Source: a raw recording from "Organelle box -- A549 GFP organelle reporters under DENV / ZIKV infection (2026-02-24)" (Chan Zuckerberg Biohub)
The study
Live A549 human lung adenocarcinoma cells, each well carrying one GFP-tagged organelle marker (MAP4, TOMM70, VPS35, ATG101, RAB11A or PEX3), were imaged every 6 h in two uninfected replicate wells, a Dengue-virus well and a Zika-virus well. The collection allows organelles to be compared with and without infection.

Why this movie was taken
It is one field of an uninfected control well (A6), one of 17 uninfected PEX3 fields (wells A6 and B6), alongside 9 Dengue and 9 Zika fields. It was not chosen for what it shows and may be uneventful. Left panel: GFP-PEX3, a peroxisome marker, as a maximum projection that may not span the whole cell depth, shown with gamma 0.7 and fixed contrast; the brightest parts can saturate. Right panel: label-free phase of the same field, one plane, reconstructed from brightfield. Spinning-disk confocal, 0.352 µm per pixel. There are only 4 frames, at 0, 6, 12 and 18 h after the first; filming began a few hours after virus was added to the infected wells. Cells can move, divide or detach unseen between frames. No bleaching, drift or focus correction was added. Machine-predicted nucleus and membrane channels are not shown.

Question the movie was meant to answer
Without virus, do the PEX3 signal, its distribution, and the cells' number and shape change over 18 h, and if so how?

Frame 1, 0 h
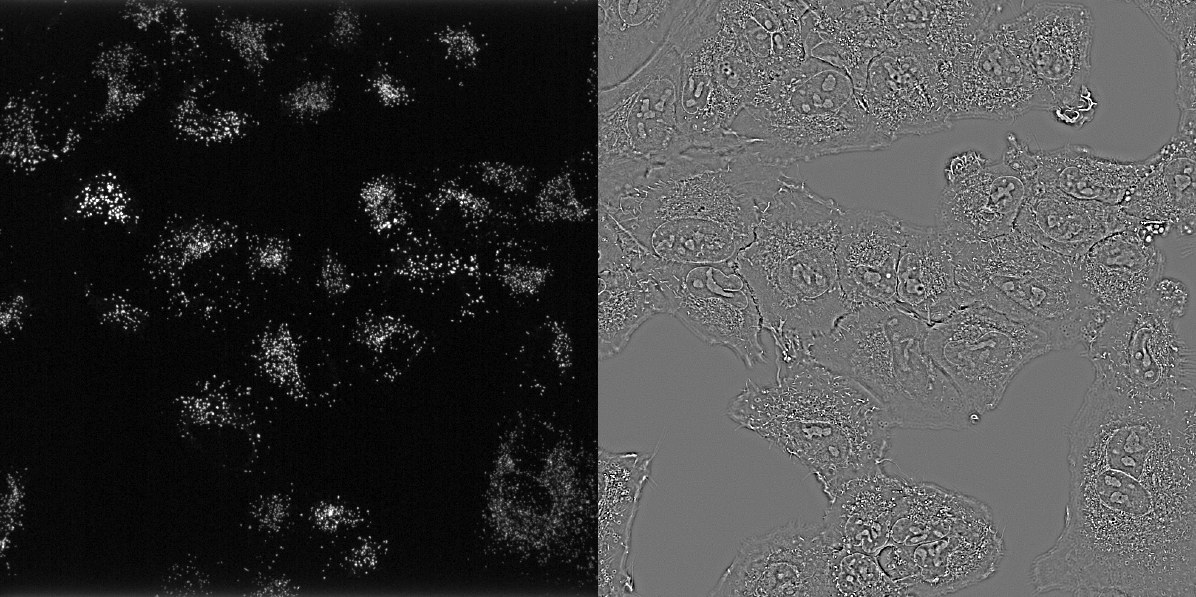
These A549 cells, a lung epithelial cancer line, carry GFP-PEX3 in the peroxisome membrane, where PEX3 docks PEX19 as it delivers new membrane proteins. Peroxisomes shorten very-long-chain fatty acids, begin ether-lipid synthesis, handle hydrogen peroxide and host antiviral MAVS signalling. They multiply by growth and fission, with some new formation, are removed by pexophagy, and move along microtubules. In other work, flavivirus infection or capsid protein alone depletes peroxisomes; capsid binds PEX19, but in A549 cells a Zika capsid that cannot bind it still caused the loss (PMC8874546). This uninfected field therefore shows how far the population changes through growth, turnover and movement alone.

The cells now look healthy and subconfluent: they lie flat in connected islands with cell-free space to spread into, and their nuclei have clear nucleoli. No cell is obviously in mitosis; a few rounded, blebbed bodies are probably dying cells or debris. PEX3 sits in discrete puncta with little cytosolic haze, as expected for a membrane protein well targeted to peroxisomes. Most puncta cluster around or to one side of the nucleus, thinning toward the edges. Cells differ strongly: one has sparse, large, bright puncta, while a very broad, apparently binucleate cell has many fine, dim ones surrounding its nuclei. Differences in reporter expression, peroxisome size or cell thickness could each contribute.

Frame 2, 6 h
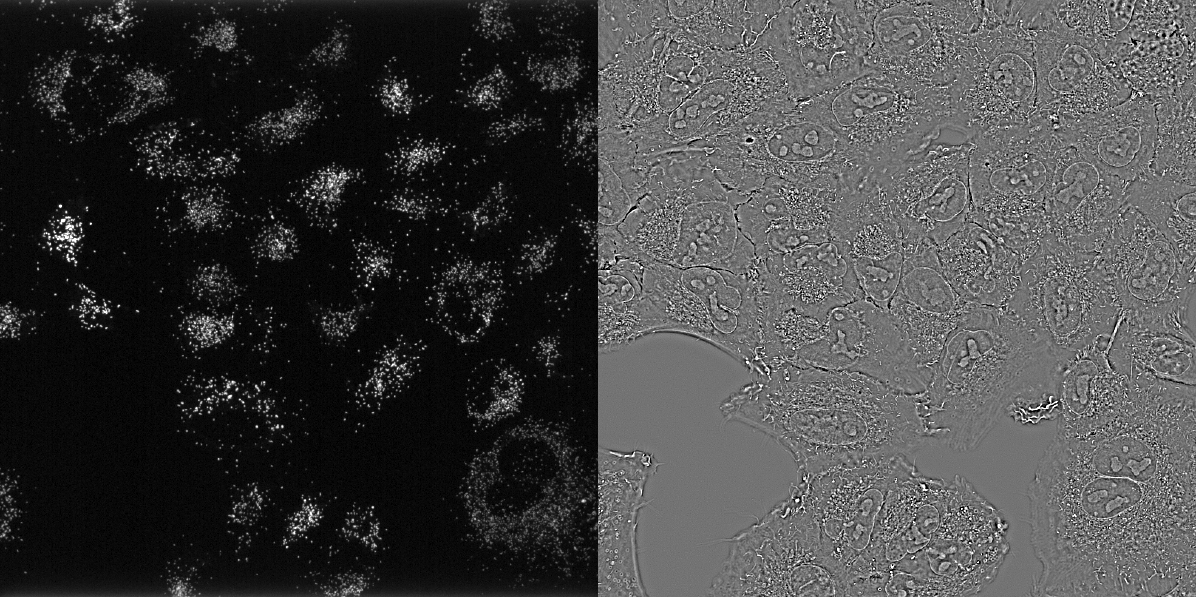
The epithelial sheet has closed most of its upper gap: the cells on either side of the cleft, already touching at one end at 0 h, now meet along nearly its whole length. Open ground falls from a bit over a fifth of the field to about a tenth. Spreading and migration probably did most of this. One cell bordering the remaining space has a broad, smooth, fan-like lamella, as expected of actin-driven protrusion, while the lower-left gap narrows only slightly. More nuclei and PEX3 clusters are in view, but no mitosis is caught, so division and cells moving in from outside the field cannot be separated.

The peroxisomes stay discrete and mostly perinuclear, with no clear loss or cytosolic PEX3 haze: countable puncta in the field rise by more than a quarter, along with the clusters. As cells move and reshape, their peroxisomes go with them, probably held near the nucleus by microtubules. The cell with large, bright puncta is apparently the same one, slightly displaced, and the broad binucleate cell keeps its fine, dim puncta, now more clearly ringing its nuclei. Those differences therefore look like lasting cell traits, though expression and peroxisome size remain unresolved.

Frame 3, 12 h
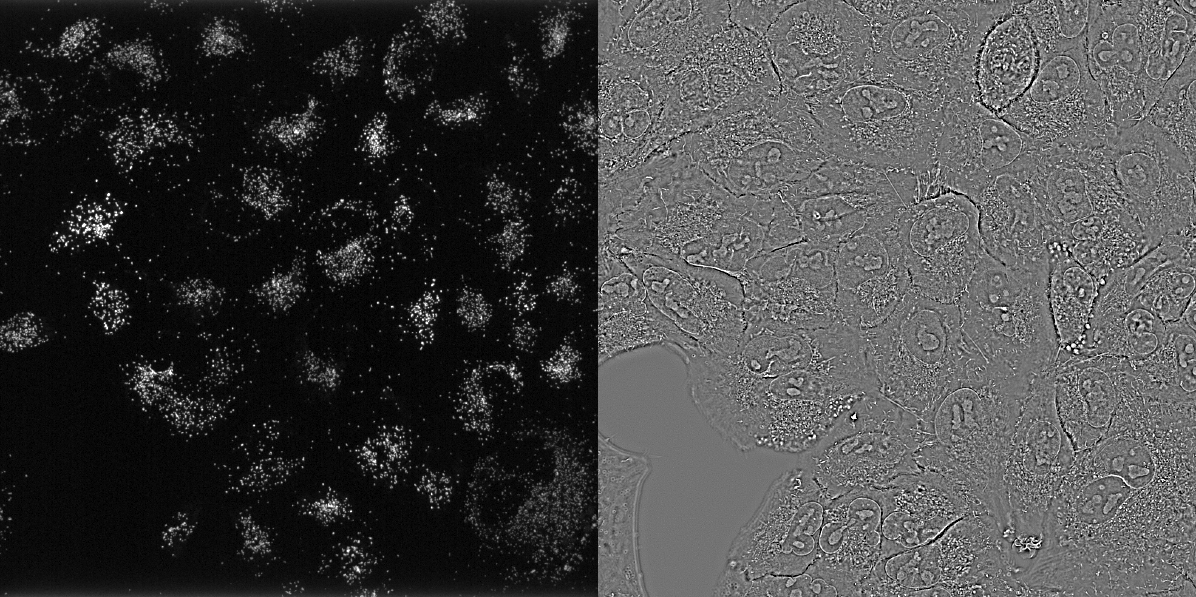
The epithelium keeps closing its open ground. The space next to the broad binucleate cell is now covered and the lower-left gap has narrowed, with a smooth lamella pushing into it, so spreading and migration continue. The monolayer looks more crowded, but no chromosome plate or separating pair is caught, so division and cells entering the field remain inseparable. Two narrow cells have sharp, strongly refracting borders, which suggests contraction away from their neighbours. They may not share a cause: the larger, lens-shaped one shows no clear nuclear outline and its PEX3 puncta lie around a central clear zone, as in a cell rounding to enter mitosis, whereas the other keeps an outlined nucleus and is edged with blebs or vesicles, so squeezing or stress is as likely.

Peroxisomes stay numerous and punctate, without clear cytosolic PEX3 haze, arguing against general peroxisome loss. Their arrangement does change: beside the gap, they form an arc around two closely spaced nuclei, with a dense, almost continuous patch against one of them, probably crowding rather than fusion. The binucleate cell's fine puncta, ringed at 6 h, now gather mainly to one side, so its dimness persists while its layout does not. Microtubule-based repositioning or cell reshaping could explain this.

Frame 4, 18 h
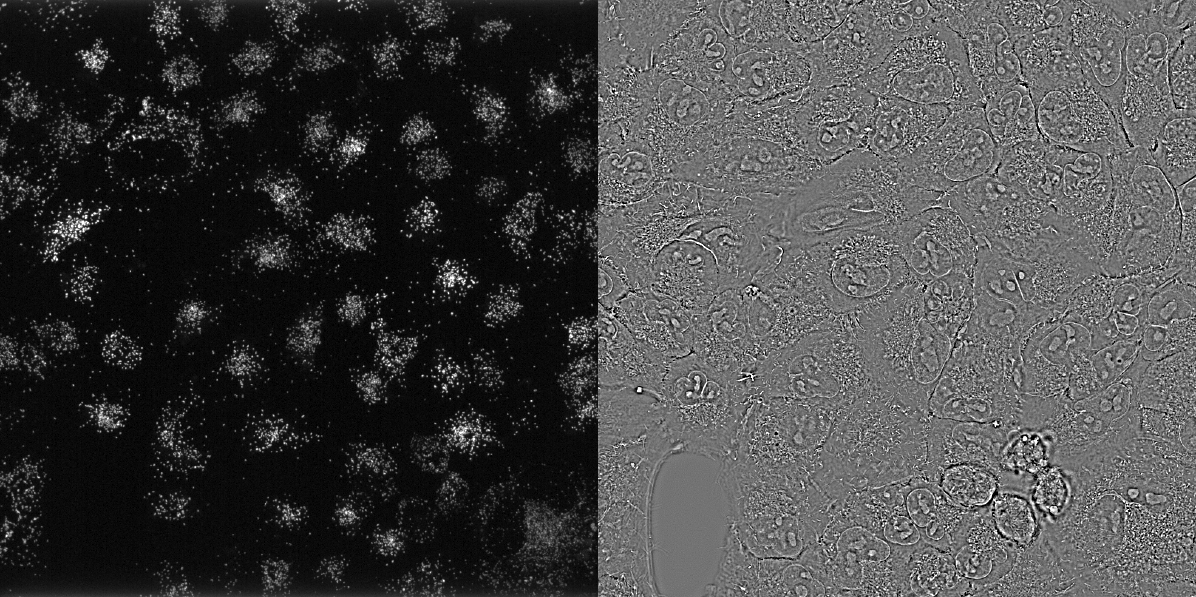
The epithelium is now almost confluent: the last open ground has shrunk to a small oval hole of about 1,000 µm² with smooth cell borders around it. Cells are packed more closely, and more nuclei and PEX3 clusters fill the field. Crowding clearly cuts each cell's spread area but tightens the peroxisome clusters only slightly, since most were already compact; proliferation is likely but still unobserved.

Four rounded, refractile cells now sit together near the dim binucleate cell, two of them strongly blebbed. Apoptosis is plausible for the blebbed pair, though dividing cells also bleb; mitotic rounding or recent division could explain the smoother pair. PEX3 is weak in all four, faintest in the smooth ones, perhaps because rounded cells rise above the imaged depth. The two narrow cells from 12 h are no longer recognisable, so their fate is unknown.

Elsewhere PEX3 stays punctate, without general loss or cytosolic haze. The bright-puncta cell apparently persists, but its puncta are now more numerous and individually dimmer, though still about twice the field's typical brightness; fission, dilution of the reporter or a change of focus could do this. The dim binucleate cell's peroxisomes pack into a dense block in the angle between its nuclei. By the hole a looser crescent remains, now beside a single nucleus and without the 12 h patch, so whether it is the same cell is unclear. Without virus, peroxisomes persist while their arrangement follows cell shape and density.

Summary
PEX3 helps install new membrane proteins in peroxisomes, which carry out lipid and peroxide metabolism and are positioned along microtubules. At 0 h, uninfected A549 cells form flat, partly joined islands around open ground, more than a fifth of the field, and their peroxisomes are discrete puncta, mostly near the nuclei. By 6 h the upper cleft has nearly closed, with a lamella at one edge pointing to spreading and migration. By 12 h only the lower-left gap is clearly open, and a lamella advances into it; by 18 h a small oval hole remains. Nuclei rise from about 35 to about 65, and PEX3 clusters and countable puncta by about 1.7-fold. Division probably contributes, but no unmistakable mitosis was caught and cells may have entered the field. The puncta persist without cytosolic haze. If cells did divide, peroxisome growth and fission must have largely kept pace, because puncta per cluster barely change. Four rounded cells appear at 18 h, two of them blebbed and possibly dying.

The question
The movie answers this partly. The PEX3 signal stays punctate in all four frames, with no general loss or cytosolic redistribution. More of the field carries signal by 18 h, chiefly because it holds more cells: puncta rise about in step with clusters. Per-cell abundance is only approximate, since crowded puncta merge, and saturation and limited projection depth could hide modest changes. Distribution changes little on average: the typical cluster radius shrinks only slightly, from roughly 8 to 7 µm. Individual cells rearrange more, as in the gap-edge arc at 12 h and the binucleate cell. Cell number and density clearly rise, and spread cells become tightly packed. Three other control fields, from both wells, also close their gaps and gain roughly 1.5- to 1.7-fold more puncta, so this field is not unusual, and one of them contains a metaphase-like cell. The share due to division here is unresolved at 6 h intervals, and this field alone cannot show a virus effect.

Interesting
First, cells keep different peroxisome phenotypes, but not unchanged: the apparent bright-puncta cell stays about three times the field's typical punctum brightness to 12 h, then falls to about twice with more puncta at 18 h, while the binucleate cell stays dim. This could reflect reporter expression, or peroxisome size, fission and turnover. Confidence is moderate, because identity is inferred across gaps and its brightest puncta saturate; tracking every 10 minutes, then staining endogenous PEX3 and PMP70, would separate these.

Second, the broad cell apparently stays binucleate for 18 h, while its peroxisomes go from a ring at 6 h to one side by 12 h and a dense block in the angle between the nuclei by 18 h. It may be a non-cycling product of failed cytokinesis with a shifting microtubule array. Binucleation is fairly secure, the explanation speculative; a cell-cycle reporter, centrosome and tubulin labels, and brief nocodazole treatment would test it.

Third, four rounded cells, all with weak PEX3, are grouped at 18 h in a newly crowded region. Crowding-induced extrusion or death is possible, as is mitotic rounding or recent division, since dividing cells also round and bleb. Confidence is low; faster imaging with caspase and DNA reporters, plus z-stacks at several seeding densities, would distinguish them.

